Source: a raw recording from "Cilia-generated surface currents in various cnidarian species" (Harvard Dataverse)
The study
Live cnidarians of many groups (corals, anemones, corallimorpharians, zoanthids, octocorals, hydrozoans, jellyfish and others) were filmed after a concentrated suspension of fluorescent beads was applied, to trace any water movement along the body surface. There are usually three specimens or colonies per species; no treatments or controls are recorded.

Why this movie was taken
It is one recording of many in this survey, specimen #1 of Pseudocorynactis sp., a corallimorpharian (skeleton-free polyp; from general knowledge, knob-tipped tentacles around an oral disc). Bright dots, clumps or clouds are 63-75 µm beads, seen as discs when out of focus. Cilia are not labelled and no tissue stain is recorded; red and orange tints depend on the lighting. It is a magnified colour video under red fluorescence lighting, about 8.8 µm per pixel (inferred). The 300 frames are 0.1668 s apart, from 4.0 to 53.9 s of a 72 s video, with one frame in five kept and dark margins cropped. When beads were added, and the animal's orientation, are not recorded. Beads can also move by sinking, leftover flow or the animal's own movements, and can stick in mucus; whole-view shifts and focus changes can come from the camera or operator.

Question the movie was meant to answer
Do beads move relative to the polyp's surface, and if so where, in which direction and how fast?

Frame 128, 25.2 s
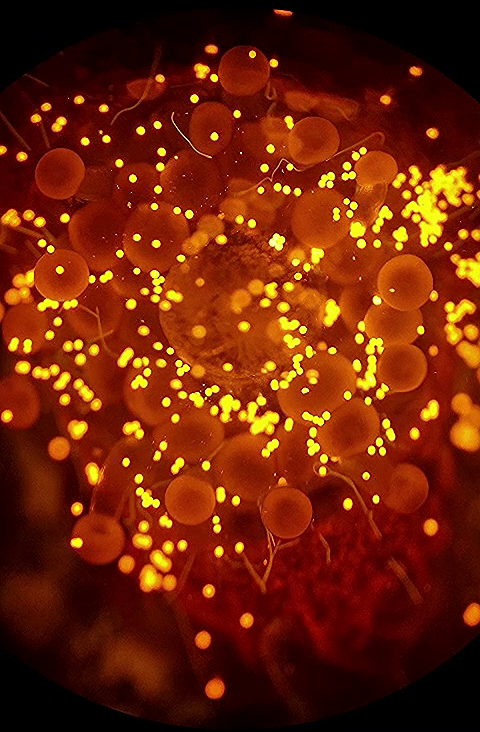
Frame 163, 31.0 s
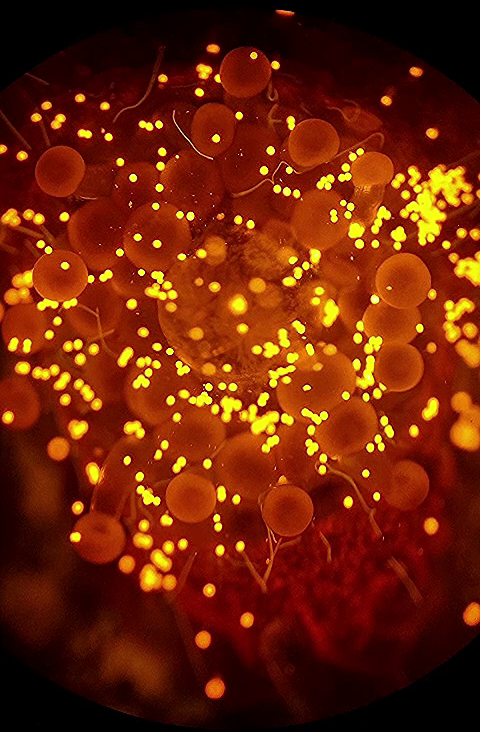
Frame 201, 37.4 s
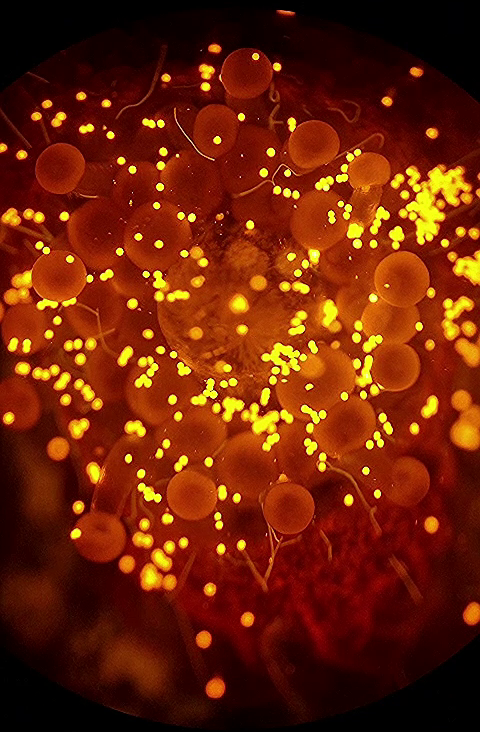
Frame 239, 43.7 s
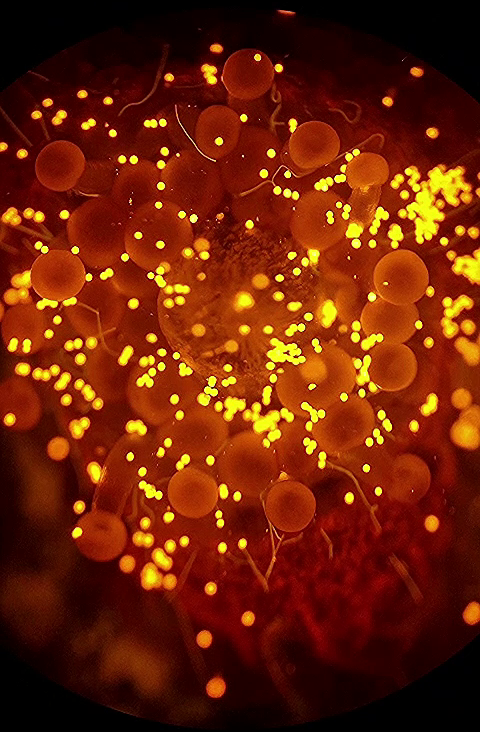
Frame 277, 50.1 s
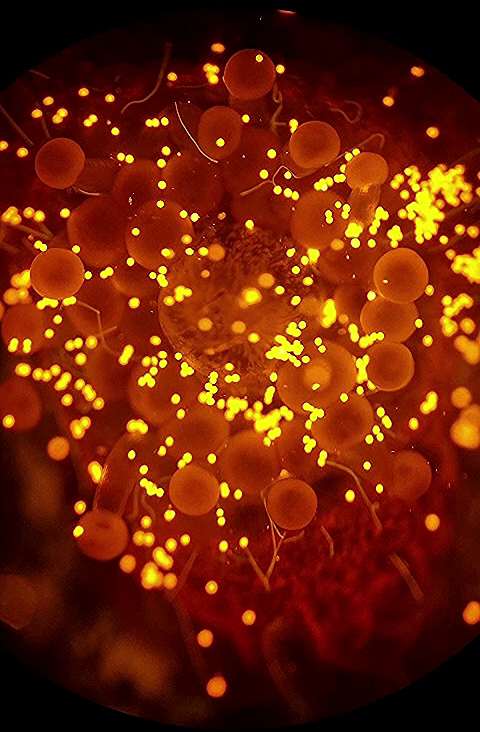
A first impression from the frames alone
A third bead-retaining site at the disc margin, opposite the two described eddies. Seen: about four to six beads just inside the rim repeatedly change arrangement from 25 s to the end (a loose group, then a line, then a compact block, then a group again) and stay within a few bead diameters of one place, beside settled beads that do not move. The notes locate standing eddies only on the dense-cluster side. Inference: local recirculation may occur at several places around the disc, perhaps at gaps between inner tentacles. Several separate cells would be harder to explain by one dish-scale eddy.

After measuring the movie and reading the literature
Weak, fading bead shuttle at left disc edge
On the quieter side of this polyp's disc a handful of beads changed places, a few of them going in and out over the rim, then slowed and clumped within about 50 seconds, with no full circling seen there although beads on the other side did circle.

The tests that would show a third eddy came out against it or could not be run. None of the tracks at the left rim makes three quarters of a turn (0 of 20 in frames 1-127, 0 of 8 in frames 128-300), while the same measure finds 11 of 66 and 13 of 45 on the right. Net turning on the left is zero in the window named. The polyp was not rotated, cilia were not arrested, and bead height was not measured.

What is seen is modest. The dense cluster lies at upper right, so the site is the left rim of the disc. Four to six beads there change from loose group to line, block and clump between 25 and about 48 s, beside settled beads that move at 1-3 um/s. A few tracks cross in both directions: 4 of 18 early, 2 of 12 in frames 128-192, and 0 of 15 afterwards. The site beads then slow to 4 um/s or less and stop changing distance. They may have stuck together, or the flow may have died; these were not separated. The right flank also slows, from 29 of 43 beads above 30 um/s to 6 of 35, so leftover flow remains a live rival.

In this specimen, beads that travel both ways are sharper when heading for the mouth: 47 of 55 beads on the right, 16 of 17 on the left, 8 of 9 at the site over the whole movie, with position-matched cells agreeing in 68 of 78. If sharp means close to tissue, water moves mouthward low down and returns above. Against this, the site split by time gives 5 of 7 and 2 of 4, and the other two specimens give only 29 of 46 and 27 of 42. Early turning on the left is opposite to the right (+3.3 turns, CI 1.1-5.8), as a tilted view of such a roll would give, but path areas did not confirm the sign. The tilt could also hide an edge-on loop at the left.

Specimens 2 and 3 each have a few circling tracks on one flank only (3 of 320, 2 of 265). Multiple sites therefore do not repeat, and separate cells at tentacle gaps were not tested.

The source paper (PMC13111671) reports mouthward currents for this species and turning particles in Fungia; margin return flow for Pseudocorynactis was not found in the parts read, and its figures could not be viewed. Ciliary vortices are known in Porites and black corals. A weak, fading part of the margin recirculation is the best account, at about even odds.

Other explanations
1) Beads already adhered and only jostling: about 20% for the whole window, and likely the state after 49 s. For: 0 of 15 two-way tracks in f193-300 and frozen distances. Against: tens of um/s beside nearly still settled beads before about 36 s.
2) Independent third eddy (first reader's inference): about 10%. For: left turning in f1-127 is opposite to the right (+3.3, CI 1.1-5.8, against -25.2). Against: no closed orbit; site CI includes zero in both windows (-0.2 to 2.9; -1.9 to 0.5); left returned-path areas, few, did not agree in sign with the turning. On the right, orbits spread over 289-26 deg, so separate cells are not resolved either.
3) Leftover flow from bead application or a dish-scale eddy: about 20%. For: motion fades on both flanks; right-hand beads faster than 30 um/s fall from 29 of 43 to 6 of 35 and left from 13 of 21 to 2 of 23, and no control exists. Against: right-hand orbits last tens of seconds in one place, and opposite early turning on the two flanks does not suit one flat eddy.
4) Camera drift or tissue movement: excluded for the main motion by settled beads. Linking errors can affect individual identities in the clump.

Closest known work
PMC13111671 (opened, source; nearest): same species and dataset, mouthward currents, turning particles in Fungia. Left as new: only the outward return and circling at the disc margin of Pseudocorynactis, not described in the parts read.
PMC13319206 (opened, passages): vortices at black coral polyps, flow up to the mouth and then laterally to tentacles, sometimes counter-rotating between polyps. Same: polyp-scale recirculation. Differs: black corals, PIV, different direction.
PMC7200650 (opened, passages): 200-500 um ciliary vortices above Porites lutea, absent when cilia are arrested. Same: similar size. Differs: small-polyped coral, imposed flow, cilia control.

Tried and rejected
Lower-right bead clump as an alternative identity: other flank. Return-to-start loop count: sparse, mixed sign on the left. Tentacle-gap alignment: not attempted, too few mobile left beads and gaps hidden by knobs. Two-layer reading in specimens 2 and 3: weak, not claimed.
Could the data handling produce it? A tilted projection can flatten a vertical loop into a line, so absence of turns at the left does not exclude a loop seen edge-on, and can make opposite turning on two flanks. Focus and overlap affect sharpness; only beads more than 9 px from a neighbour were used. The excerpt (4.0-53.9 s of 72 s, one frame in five) hides what happens later; sampling at 0.167 s is fine for these speeds. No averaging was involved. Other searches gave nothing closer.

